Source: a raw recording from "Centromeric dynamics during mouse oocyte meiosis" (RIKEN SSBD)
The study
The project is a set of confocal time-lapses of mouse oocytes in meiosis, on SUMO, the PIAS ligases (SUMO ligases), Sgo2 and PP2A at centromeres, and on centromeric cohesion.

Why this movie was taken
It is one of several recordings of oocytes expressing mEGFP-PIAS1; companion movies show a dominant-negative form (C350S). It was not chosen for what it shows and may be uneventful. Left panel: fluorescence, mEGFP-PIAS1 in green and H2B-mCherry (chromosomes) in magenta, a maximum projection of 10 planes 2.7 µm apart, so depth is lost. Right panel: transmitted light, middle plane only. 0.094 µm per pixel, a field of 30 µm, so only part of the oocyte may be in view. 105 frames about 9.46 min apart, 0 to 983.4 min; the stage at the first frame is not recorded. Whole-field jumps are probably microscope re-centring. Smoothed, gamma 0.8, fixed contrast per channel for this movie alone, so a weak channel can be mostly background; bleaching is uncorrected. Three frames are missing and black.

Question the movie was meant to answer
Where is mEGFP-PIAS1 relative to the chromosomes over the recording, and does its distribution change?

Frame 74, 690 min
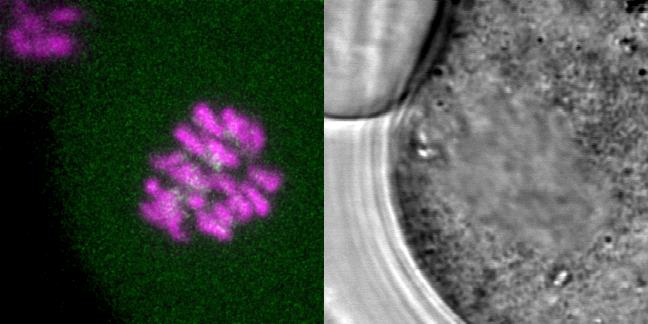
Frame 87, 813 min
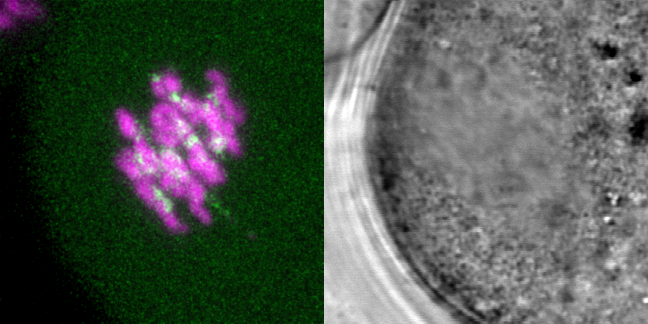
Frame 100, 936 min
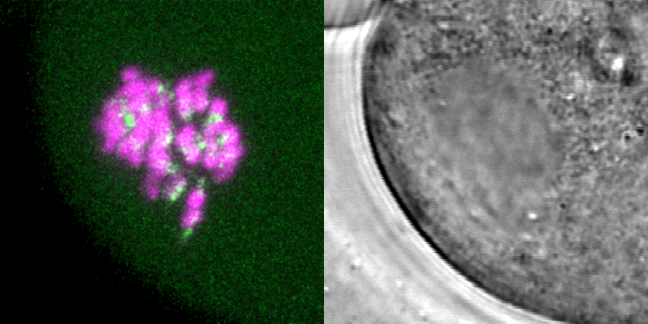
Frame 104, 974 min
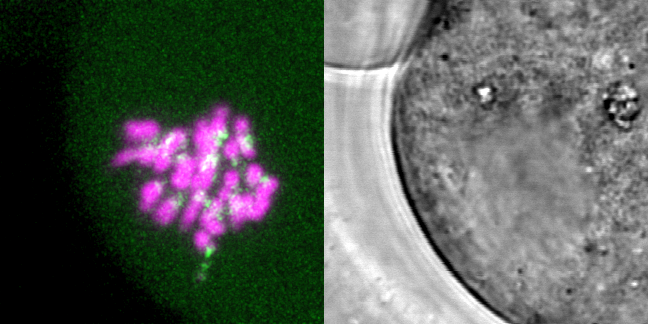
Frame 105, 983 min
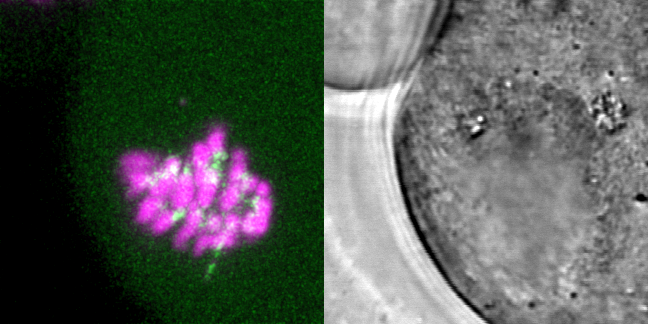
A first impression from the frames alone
A single thin PIAS1-positive strand points away from the dyads and stays parallel to the rods as the set turns. Seen: a 2-4 µm strand lies outside the set at 747-870 min. While the rods turn by about 60° between 813 and 870 min, it stays on its flank and remains roughly parallel to them. A second strand at 955-983 min leads from the outer end of one projecting chromosome and also runs along the rods. H2B is faint or absent along both, with an occasional speck near the tip. Inference: each strand probably lies along the spindle axis and points poleward. A general microtubule coat should label many fibres on both sides, so seeing one at a time favours stretched pericentromeric chromatin of one chromosome, or a PIAS1 assembly drawn out from its kinetochore. Companion oocytes reportedly form similar strands. Pulled-out satellite chromatin carrying a SUMO ligase would be unusual.

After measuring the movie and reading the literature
SUMO-ligase threads project from mouse egg chromosomes
In two of four mouse oocytes expressing a tagged SUMO ligase, thin threads of the ligase repeatedly stuck out several micrometres from the chromosomes, some with a dot of histone towards the far end, as might happen if material near a centromere were drawn out, though neither its DNA identity nor any pulling was tested.

No file here carries a satellite, kinetochore or tubulin label, and there is no mEGFP-only movie, so what the strands are made of and what pulls them, if anything, stays untested.

What is seen. In meiosis II a thin mEGFP-PIAS1 strand leaves one flank of the chromosome set for about two hours. A detector blind to its position finds it in 12 of 13 frames, against hits in 2 of 34 frames before it. As the rods turn by 57 degrees the strand turns by 46. It also follows the organelle-poor clear zone, probably the spindle: 11 of 11 frames at the tightest threshold, 7 of 11 at the loosest. A second strand, detected in frames 103-105, leaves one off-plate chromosome; it lies near the rods but 18-34 degrees off the clear zone, and its earlier pieces were not aligned with the rods. So the alignment claim is kept for the first strand only.

The first reader called histone faint or absent. It is faint but measurable, with a clear peak beyond the main green peak in 5 of 14 frames. Much of the strand is nevertheless green with little red, which suits a non-DNA assembly as well as thin chromatin.

Companions. Lasting strands of several micrometres occur in 2 of 4 wild-type oocytes, this one and L1. In L1, which shows no anaphase in the frames viewed, foci at bivalent ends become caps and then strands on both sides of the plate, and a histone peak accompanies the distal end of one strand in 7 of 8 frames. L7 and L2 show only short or brief pieces. L2, the other oocyte in meiosis II, has no lasting strand. The dominant-negative movies test nothing, because that fusion is not on the chromatin.

Could processing make this? Maximum projection of planes 2.7 µm apart can fake continuity, attachment and a tip dot by overlaying objects at different depths, and it distorts angles and lengths. Smoothing, gamma and black-level clipping affect faint red. They would hardly make a strand that persists and turns with the set.

I favour drawn-out centromere-proximal chromatin (about 60%) over a PIAS1 assembly without DNA (about 22%). Overexpression, culture or light may be the cause. The nearest paper opened reports stretched centromeric fibres in fixed LSH-null mouse oocytes. Left as new is the live course of a PIAS1-bearing strand. The source paper was not found, so it may already describe it.

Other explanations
1. A PIAS1/SUMO assembly drawn or shed from a centromere along microtubules, not DNA: about 22%. For: green-rich, beaded, little red in mid-strand. Against: histone peaks on some strands, although these might be a small separate fragment.
2. Threads linking chromosomes or chromatids (catenated DNA) or a chromatin fragment: about 10%. For: the L1 thread towards an isolated bivalent, green between L2 chromosomes. Against: the main strand ends free in projection. Overlaps with the main reading.
3. PIAS1 coating of microtubule bundles: about 6%. For: parallel to the clear zone in the first episode. Against: few fibres, focal origin, histone dots.
4. Noise, bleed-through or projection alone: about 2%. Against: 12 of 13 frames versus 2 of 34 before.
The first reader's 'one at a time' argument does not generalise: L1 shows several on both sides (frames 77-84).

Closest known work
Nearest opened: PMC7478982 (passages), LSH-null mouse oocytes: meiosis I sister kinetochores fragment and stretch into fibres, and CREST-labelled stretched chromatin fibres. Same: stretched centromeric chromatin in mouse oocytes. Differs: mutant, fixed, no PIAS1, no time course. Left as new: the live sequence and the PIAS1 label on the thread, in intact-genotype but overexpressing oocytes.
PMC9194678 (opened, passages): SUMO at peri-centromeric heterochromatin of maturing mouse oocytes; no strands in the passages read.
Abstracts only, not opened: PMC4207608 (fly oocyte heterochromatic threads between homologues); PMC3816256 (Sgol2 limits bivalent stretching); PMC3338505 (centromeric ultrafine bridges).
Memory leads, not read: Houlard 2015 on condensin and Zielinska 2019 on kinetochore fragmentation; the identifiers tried were not in the collection.

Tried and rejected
A loose detector gave many false hits in germinal-vesicle frames, so only later frames are used. Plate-normal from the chromosome mass was too round (aspect 0.66-0.97) and disagreed with the strand in several frames, for example 157 vs 28 deg in frame 89, 93 vs 53 in frame 90 and 159 vs 8 in frame 92. Rod alignment in L1 cannot be tested. dn movies rejected as negative controls: chromatin green is no higher than cytoplasm (L30 frame 90, 22 vs 22; L21 frame 75, 28 vs 28) against 73 vs 43 in main frame 80. dn hits: 3 small ones in 81 L30 frames; the L21 hits from frame 90 on are a body away from the chromosomes. A check spans and the L21 bleed test are not used.

